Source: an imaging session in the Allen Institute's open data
# A moving eye helps decide which cells of visual cortex answer a picture

Show a mouse the same photograph hundreds of times and the cells that prefer it seem remarkably unreliable. In this patch of primary visual cortex, a typical responsive cell gave a clear response to only 14% of the flashes of its favourite picture. Yet many of the failures were orderly. The mouse's head was fixed, but its eye kept moving, and many cells answered their picture only while the eye pointed within a narrow zone. One eye movement could silence one set of cells and recruit another, with nothing changed on the screen.

The same patch held a second surprise: a third of its responsive cells fired after the picture had gone. Which cells were active depended on the picture, on where the eye pointed and on the moment within the flash cycle. Running more than doubled their responses.

## The circuit and the experiment

Layer 2/3 of primary visual cortex (V1) receives signals from the eye by way of the thalamus and layer 4, and passes its output to higher visual areas. Each of its excitatory cells responds to particular patterns in a small part of the visual field, its receptive field. That field is anchored to the retina, so it slides across the screen whenever the eye turns.

This Allen Institute session followed 110 excitatory cells, 175 micrometres deep, in one 129-day-old female mouse. The cells made the calcium indicator GCaMP6f, which brightens when they fire; wholly silent cells are easily missed. The mouse had been trained to lick for water when a repeating picture changed. On this day the spout was withdrawn and it only watched, free to run on a disc. It had seen these eight photographs in just one earlier session.

For an hour, pictures appeared for 250 ms, separated by 500 ms of grey. The picture changed 360 times, and 185 flashes were omitted. Five minutes of grey screen came before and after, and a short repeated film ended the session.

Fifty-two cells (47%) were clearly responsive, meaning that they distinguished the pictures and that their favourite raised their fluorescence by at least 2% on average. They were very selective: in 42 of them, no second picture reached half the response to the best. A typical flash and the grey after it drew a clear response, a rise above 10%, from just three of the 110 cells. Even so, the population identified the picture on 73% of single flashes, where chance is 12.5%. Such figures depend on how firing is inferred from fluorescence: the Institute's own, sparser estimate gives 48%.

All measurements come from this one session; other work and guesses are marked.

## 1. Many cells need the right picture and the right eye position

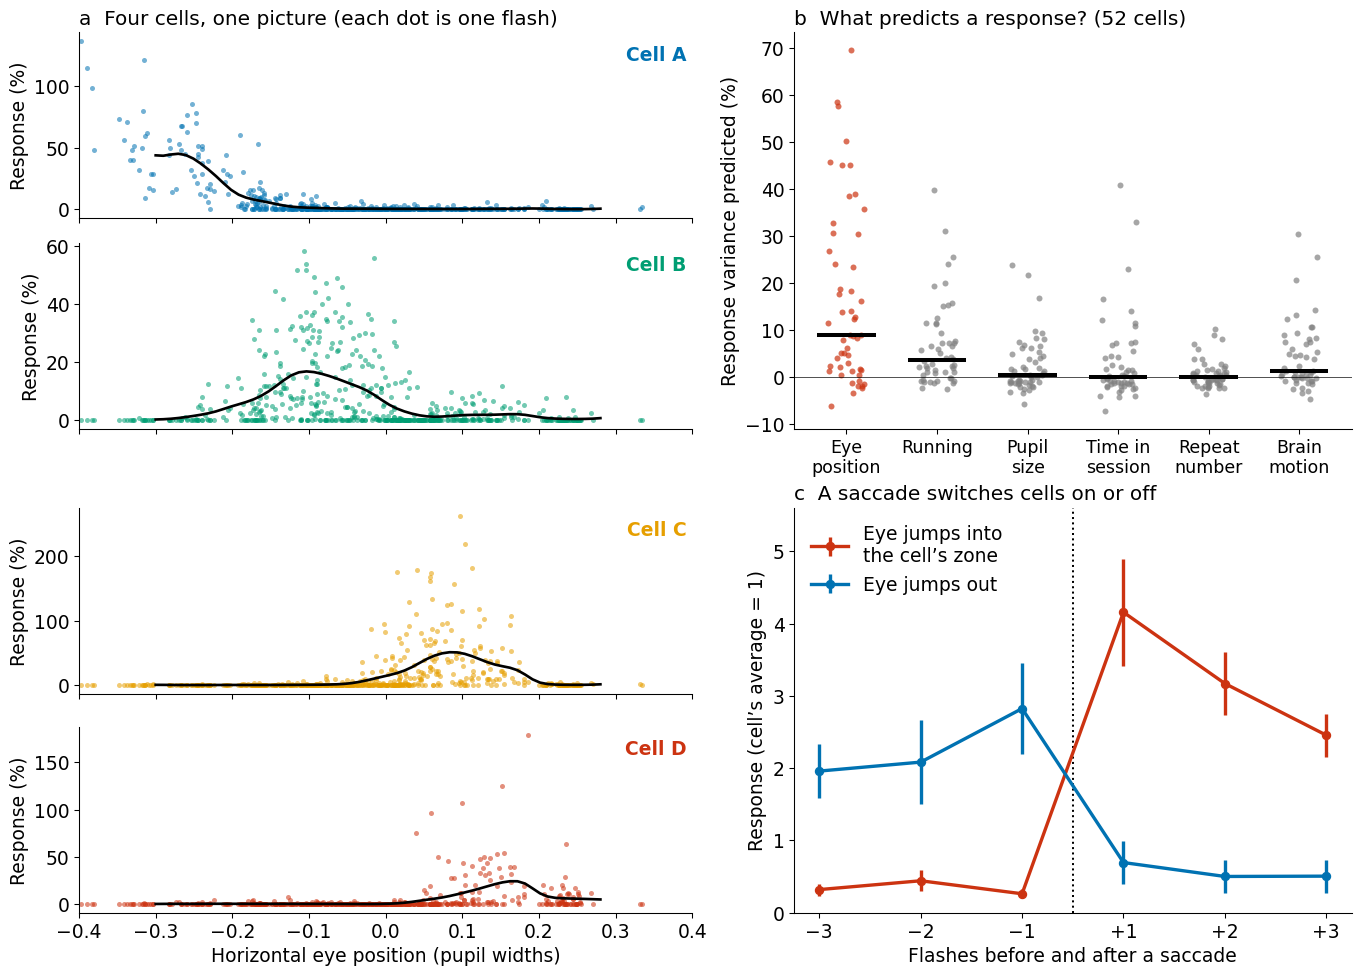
During the hour the eye made about 450 saccades, or rapid sideways jumps. Between jumps it crept steadily in one direction while the mouse ran, and held nearly still while it rested. Eye position is given here in widths of the mouse's pupil. The usual range spanned half a pupil width, and a typical saccade covered 0.26. For scale, saccades in other head-fixed mice average about 7 to 12 degrees (eNeuro 2023, PMC10506534; Meyer and colleagues 2020, PMC7284311).

The four cells in panel a all preferred the same photograph, but each answered it at a different eye position. As the eye crossed its range, they handed the picture from one to the next.

Horizontal eye position influenced 41 of the 52 responsive cells beyond chance. With the largest bursts scaled down, it predicted a median 9% of the flash-to-flash variance in their responses, against 4% for running and about 1% or less for pupil size, elapsed time, repeat number or brain motion (panel b). Unscaled, its share was 5%, and most of a typical cell's variability remains unexplained. But in 25 cells it predicted at least a tenth of the scaled variance, and in the most extreme cell 70%.

These 25 cells typically responded clearly on 45% of flashes in their best quarter of eye positions, and essentially never in their worst quarter. In the 13 whose zone had both edges within the eye's range, its median width at half height was 0.16 pupil widths, less than one ordinary saccade.

Saccades in the middle of a run of identical pictures provided a natural experiment (panel c). When the eye jumped into such a cell's zone, its response rose from 0.3 to 4.2 times its average by the next flash. When the eye jumped out, the response fell from 2.8 to 0.7.

A general rise in arousal cannot easily explain cells that switch in opposite directions at once. The zones also stayed in place between the two halves of the hour (correlation of best positions 0.92), although the mouse's behaviour changed greatly. Nor were the cells merely reflecting the glow of surrounding nerve fibres, the neuropil. Eye position predicted 30% of the variance in these 25 cells, but only 4% in the neuropil around them.

The probable mechanism is simple geometry. A cell fires when a suitable edge or texture falls in its receptive field, and a turn of the eye carries that feature in or out. A preprint on marmoset V1 similarly attributes much apparent noise to shifts of the retinal image (PMC13738441).

Geometry may not explain everything. The population tracked eye position well during a known picture (correlation 0.77), but also weakly on a blank grey screen. There, eye position varied with running, and allowing for the mouse's state lowered the correlation from 0.41 to about 0.3. The screen's edges, a signal about eye position itself, or associated body movements could contribute. Saccades in head-fixed mice are known to accompany attempted head turns (Meyer and colleagues 2020).

## 2. Preferences survive the hour better than they survive a glance

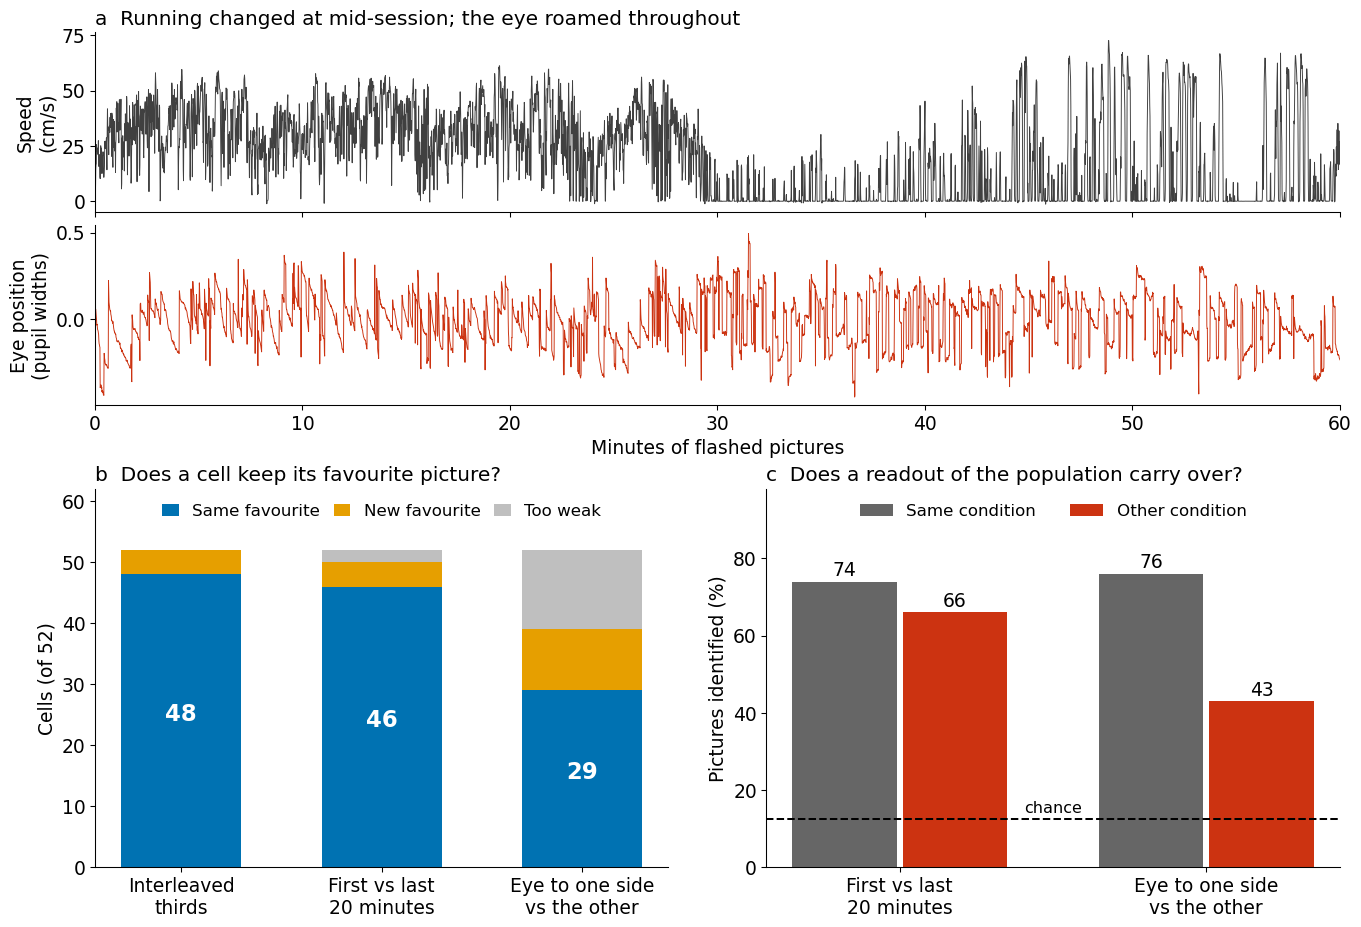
Between the first and last 20 minutes, 46 of the 52 cells kept their favourite picture. That is close to the 48 that did so between interleaved samples of the same size. Between the two outer thirds of eye positions, only 29 did. Thirteen lost their preference on one side, where they barely responded. Ten responded best to a different picture on each side, against four between interleaved samples.

The population behaved likewise. A readout of picture identity learned at one end of the hour lost little at the other end, falling from 74% to 66% correct. A readout learned with the eye to one side fell from 76% to 43% when the eye moved to the other. That is still well above chance, so part of the code tolerates the shift.

Eye position also shaped which cells fired together. Among 88 pairs of cells that responded during the same favourite picture, 20 tended to fire on different flashes (correlation below −0.1). Such pairs might look like rivals inhibiting each other. With eye position accounted for, only four remained.

Response strength was less stable than preference. It changed more than twofold between the halves of the hour in 21 cells, compared with five between interleaved samples. Part of this followed running, but perhaps not all. Three cells sharing one favourite picture fell to 6–17% of their early response even when the mouse ran with its eye in the right place. They kept their resting brightness and could still produce large signals, so they had probably stayed in focus. However, only 25 late flashes met those conditions, and the running was slower.

The likely picture is of fixed feature preferences, set by each cell's connections, receiving a shifting retinal input at a varying gain. A cell's "favourite picture" is often a favourite view of that picture.

## 3. A second set of cells reports the picture that has just vanished

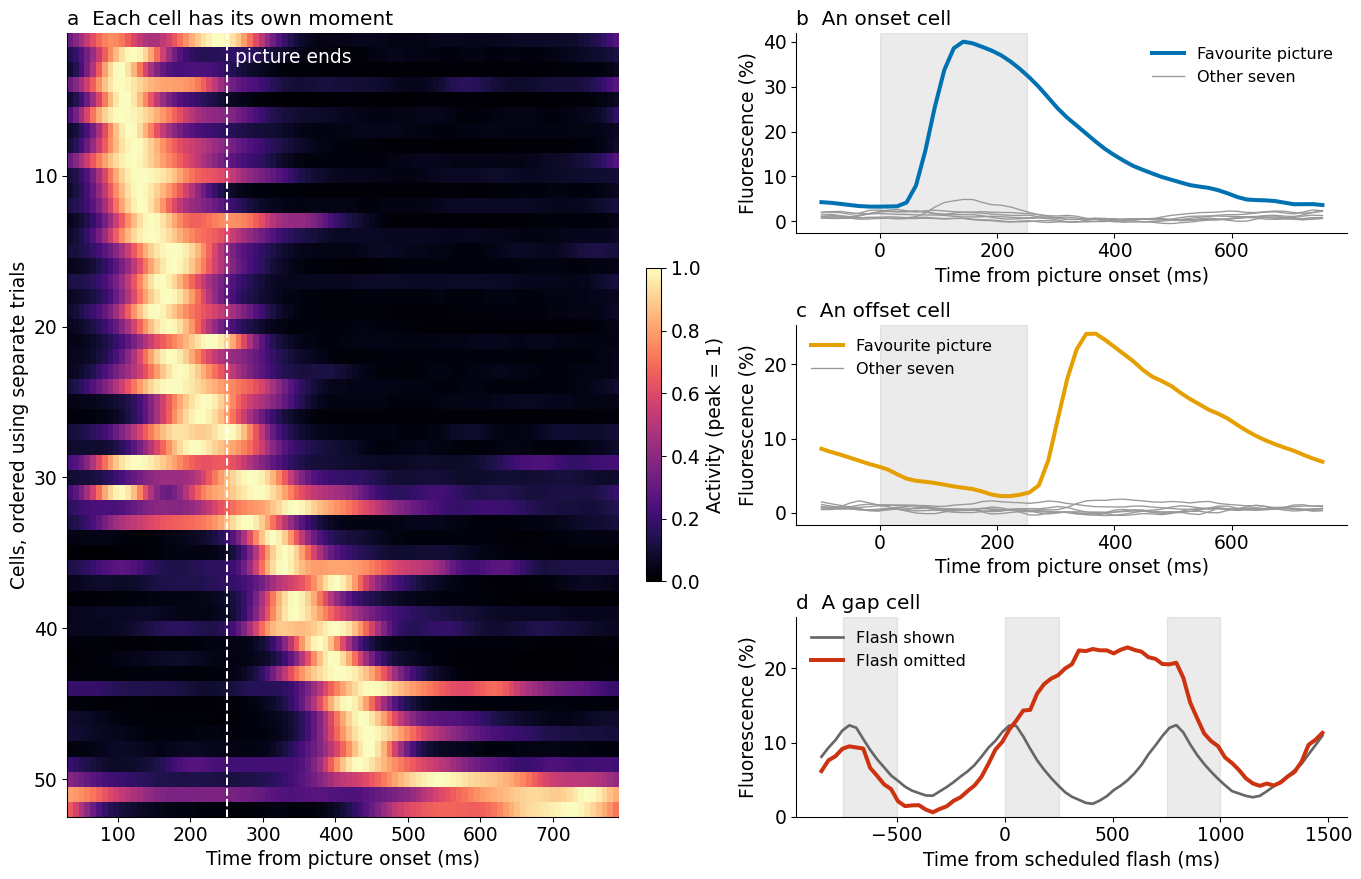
The responsive cells fired in a dependable order. Thirty-two onset cells responded mainly during their favourite picture, with activity peaking at a median of 155 ms. Seventeen offset cells peaked at a median of 369 ms, about 120 ms after the screen returned to grey. Three more became active late in the gap. A few cells straddled onset and offset, but most gave only about a ninth as much activity in the other period.

For its favourite picture, each cell kept precise time. Its peak differed by a median of 8 ms between independent sets of trials, and the order of the cells was almost unchanged (rank correlation 0.94). But timing depended on the picture as well as the cell. Of 20 cells that also answered a second picture, often weakly, seven switched between onset and offset, so the two groups need not be fixed cell types.

Offset cells were selective too (panel c). One photograph was the favourite of five offset cells and no onset cells; another, of six onset cells and no offset cells. Activity just after a flash identified the vanished picture 51% of the time, and the offset cells alone managed 42%. This was largely a new pattern, correlating only about 0.2 with the pattern during the picture. A readout learned during the picture scored only about 30% afterwards. The reverse transfer was better, probably because the onset cells' calcium lingers.

Offset cells needed a real picture. When a flash was omitted, their activity at the usual moment was only a few per cent of normal, so they were not keeping time with the rhythm. They responded almost as usual on flashes with no nearby saccade.

The probable explanation is that removing a picture is itself a patterned stimulus. Dark regions brighten and bright regions darken, favouring cells tuned to the opposite contrast. Rebound from picture-specific inhibition could also contribute. Because every flash had the same length, this session cannot strictly separate a response to the picture's end from a very delayed response to its start.

## 4. A few exceptional cells dominate the grey intervals

The three gap cells supplied 15% of all activity during the hour of flashes. Their activity climbed during grey and was cut off by the next picture. When a flash was omitted, two of them simply carried on. In the clearest, fluorescence reached about 22% above rest, when a picture would have pushed it down to 2% (panel d above). The population as a whole was about a fifth less active during an omission than during a repeated flash.

These cells could be mistaken for detectors of a broken expectation. But all three were also active during minutes of plain grey, when no flash was due. The continuous film reduced their activity by about 70–90% relative to the grey just before it. They most likely fire when released from inhibition driven by visual patterns. The clearest cell, unlike the other two, was about four times as active during omissions as during the opening grey period, which suggests an added rebound.

In other work, inhibitory VIP cells ramp up similarly between familiar pictures, while ramping is not prominent in the excitatory population (Garrett and colleagues 2020, PMC7043888). A study of passively stimulated mice attributes such ramps to recovery from the last stimulus, without any need for prediction (Science Advances 2026, PMC13496207).

The single most active cell was different again. It was an offset cell that responded strongly to the end of five of the eight pictures, and it alone supplied a tenth of all activity. On steady grey and during the film it fell below a tenth of that level. Population averages therefore lean heavily on four atypical cells.

## 5. Running more than doubles responses

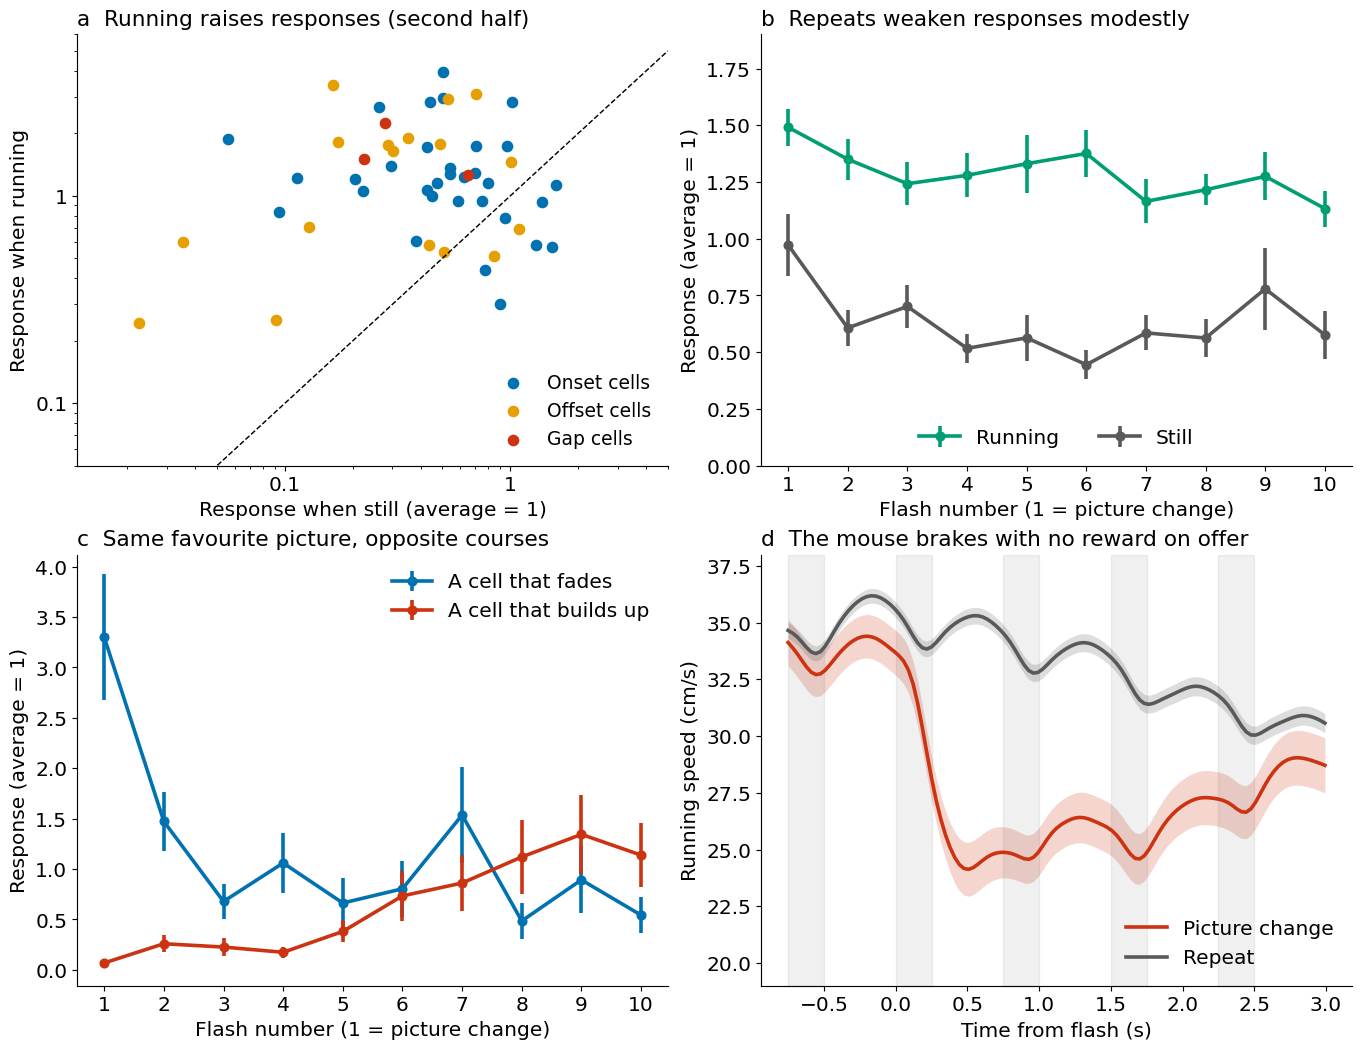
The mouse ran during 97% of flashes in the first half hour, at about 32 cm/s. It then stopped rather abruptly, and ran during only a third of the remaining flashes. Those later bouts separate running from elapsed time.

Within the second half, and allowing for eye position, the median cell responded 2.6 times as strongly during running as during rest. Forty-three of the 52 cells increased (panel a). Late running restored the median response to its early level (ratio 1.02), so the population had not simply tired of the pictures. Identification of the picture improved from 58% at rest to 75% during these bouts.

Running did more than scale all cells equally. A few responded better at rest, and only 36 of the 52 kept the same favourite across the two states, against about 45 expected from samples this small.

Pupil size, a common index of arousal, did not account for the gain. Running still roughly tripled responses at similar pupil sizes. In the resting mouse, a large pupil brought no benefit over a small one (ratio 0.97).

Increased gain during locomotion is well established in mouse V1. One proposed route is that VIP cells suppress other inhibitory cells, although recordings during visual stimulation show that this is incomplete (eLife 2016, PMC5030095). The large effect here may arise because these cells sit near threshold, where a little extra drive turns failures into bursts.

## 6. Repetition weakens some cells and strengthens a few

Onset and offset cells together responded 1.4 times as strongly to the first flash of their favourite picture as to its fifth and later flashes (95% interval 1.2–1.6), or about twice as strongly by the sparser estimate of firing. An often repeated picture seen while running drove these cells roughly as strongly as a newly changed one seen at rest (panel b).

The average concealed opposite behaviours. Twelve of these 49 cells responded more than twice as strongly to the first flash, where chance would give two. Eight responded less than half as strongly, where chance would give four. These tendencies were moderately reproducible across independent trials (rank correlation 0.47).

Two cells with the same favourite picture show the extremes (panel c). One dropped to a fifth of its first response by the third flash. The other almost ignored the first flash and built up over several seconds, responding about six times as strongly to flashes seven to ten as to the first three. It grew in 16 of the 18 runs of that picture in which it was active. The growth persisted among flashes seen at high running speed.

Fading probably reflects adaptation, such as the depression of recently used synapses, which has been proposed as the short-term memory behind this task (Hu and colleagues 2021, PMC8480767). Build-up could arise if a cell's inhibition fades faster than its excitation. Other work has traced opposite forms of adaptation in V1 to different inhibitory circuits (Nature Communications 2022, PMC8873261), but no inhibitory cells were recorded here.

## 7. The change signal still reaches the legs

No water was available, yet the mouse reacted to the changes. Across 223 changes that arrived while it ran, it slowed by an average of 9 cm/s from about 34 cm/s, beginning roughly 200 ms after the new picture appeared (panel d). Ordinary repeats brought a brief dip of about 2 cm/s, but a lasting drop of less than 1 cm/s. Scheduled "changes" in which the picture stayed the same brought no lasting drop.

Braking weakened from 14 to 5 cm/s over the first half hour, but it was present again in the final bouts. It also depended on the incoming picture. Six pictures caused drops of 9 to 16 cm/s, and two caused almost none.

This patch's early response to a change did not predict how hard the mouse braked (rank correlation 0.02), perhaps because it views only part of the scene. A reasonable guess is that the braking is a remnant of the trained habit of slowing to lick, though an untrained orienting response could look the same. Either way, the visual system still detected changes during nominally passive viewing.

## What this patch suggests about seeing

These cells give a sparse, well-timed report of what falls on one part of the retina. A new picture changes which of them fire, but so do a saccade and the picture's own disappearance. Indeed, a repeated picture seen after a saccade recruited about as many newly active cells as a changed picture did: 3.6 and 3.4 on average, against 1.3 for an ordinary repeat. A downstream circuit could not safely treat fresh activity in these cells as proof that the world had changed. It would presumably need to pool across many receptive fields, or to know when the eye had moved.

The cells that seemed unresponsive should be read in the same light. Of those 58, eleven reached twice the response criterion within one band of eye positions, and 25 responded reliably to the film. Much of their silence probably means that the right feature had not yet landed in the right place.

